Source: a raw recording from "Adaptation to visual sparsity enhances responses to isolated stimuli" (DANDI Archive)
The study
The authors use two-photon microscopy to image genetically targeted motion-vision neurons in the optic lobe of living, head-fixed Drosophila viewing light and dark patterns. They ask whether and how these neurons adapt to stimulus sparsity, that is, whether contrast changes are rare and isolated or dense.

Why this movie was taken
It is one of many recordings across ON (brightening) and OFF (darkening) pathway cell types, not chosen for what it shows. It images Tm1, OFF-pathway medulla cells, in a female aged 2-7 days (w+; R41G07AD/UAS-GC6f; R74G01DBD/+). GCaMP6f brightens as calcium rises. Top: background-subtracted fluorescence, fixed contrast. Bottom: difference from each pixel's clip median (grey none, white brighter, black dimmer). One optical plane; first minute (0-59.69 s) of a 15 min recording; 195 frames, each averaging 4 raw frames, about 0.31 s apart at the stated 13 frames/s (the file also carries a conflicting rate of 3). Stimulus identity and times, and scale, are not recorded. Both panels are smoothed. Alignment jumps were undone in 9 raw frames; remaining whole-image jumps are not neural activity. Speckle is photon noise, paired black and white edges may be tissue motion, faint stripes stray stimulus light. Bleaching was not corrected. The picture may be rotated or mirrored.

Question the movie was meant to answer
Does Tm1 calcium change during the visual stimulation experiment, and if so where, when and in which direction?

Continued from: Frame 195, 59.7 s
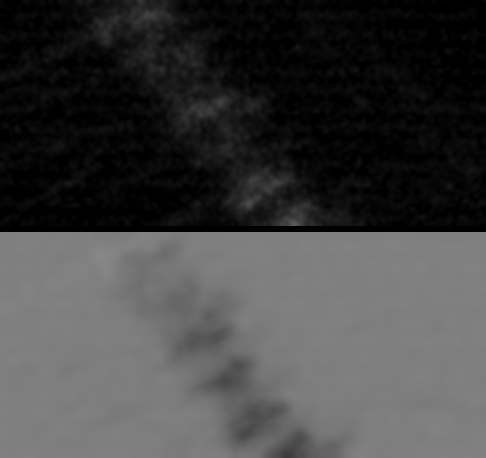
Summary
Tm1 neurons repeat across visual columns. From other work, they depolarise when their patch darkens, and their calcium rises as they signal to T5. Here GCaMP6f probably reports repeated calcium entry and clearance in a row of arbors, each perhaps one column or a few.

Early brightness is unreliable because the tissue moves until about 3.7 s, when stray stimulus light first appears and the display probably starts. Calcium falls by 11.7-12.9 s, then runs at nearly twice its median from about 15 to 30 s, with dips near 18.8 and 20.9 s. Neighbours diverge at 24.9-26.2 s, and most decline by 31.1-31.4 s. Four lower columns surge together at 31.7 s, and most of the layer falls at 36.9-37.5 s. Later troughs near 43, 48.6 and 55.7 s each end in a one-step rise, at 43.7, 48.9 and 56.0 s. The two lowest columns surge at 52.3 s, others follow by 53.5 s, and all are low by 58.5 s. Movement and focus exaggerate several of these swings.

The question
Yes, probably. Tm1 calcium changes in both directions, mainly in the middle and lower arbors. Many are high at 24.6 s and low at 37.5 and 58.5 s. The best evidence that this is calcium is opposite change within stable outlines: one arbor fades while another rises at 24.9-26.2 s, and the lowest arbor falls while its neighbour climbs at 52.3-52.9 s. The surge at 31.7 s also leaves the arbors' texture intact.

Visual timing is supported, not proved. After the stray light appears, large shared rises here come about 6 s, or a multiple of it, apart, at 7.4, 19.1, 31.7, 43.7, 48.9 and 56.0 s. Six of the ten largest rises fall within 0.31 s of those in another Tm1 fly, against about two expected by chance. Mi1 cells in a third fly follow the same rhythm, while a further Tm1 fly shows it nearly a second later. The direction of contrast is unknown. In other work Tm1 terminals did not respond to bright bars (PMC8371135), so falls more likely mark OFF excitation ending than an active response to brightening. The frames at 0.0, 43.4, 48.6 and 59.7 s are weak evidence because movement or focus also changes, and adaptation to sparsity cannot be judged.

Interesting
1. The rhythm of about 6 s appears in an OFF cell and an ON cell, so the stimulus may change both polarities at once, or respond through edges moving over many columns. I am fairly sure of the shared timing, not of the pattern. Recording the display signal beside both cell types would test this.

2. Adjacent arbors often part company: four columns jump together at 31.7 s but only the upper middle goes on to peak near 33.5 s, and it recovers before the neighbour at 38.8-39.4 s. This could reflect separate visual inputs or local gain. I am moderately sure of the asynchrony, not its cause. Mapping each arbor's receptive field, then replaying identical patterns and darkness, would test this.

3. Calcium stays high for about 15 s, although from other work Tm1 responses to a lasting step decay back to baseline (PMC7069908). Repeated events, slow clearance or a drift in depth could explain it. Voltage imaging alongside faster calcium imaging during single dark flashes would separate the first two.

4. Small, fainter patches flank the main arbors on the side away from the clearest fibres. The one beside the lowest arbor follows that arbor even after the shared swings are removed, as a second branch of the same cells would; the other two show little of this. Confidence is low, since focus changes affect both. Single-cell labelling and volumetric imaging with a calcium-insensitive marker would test this.

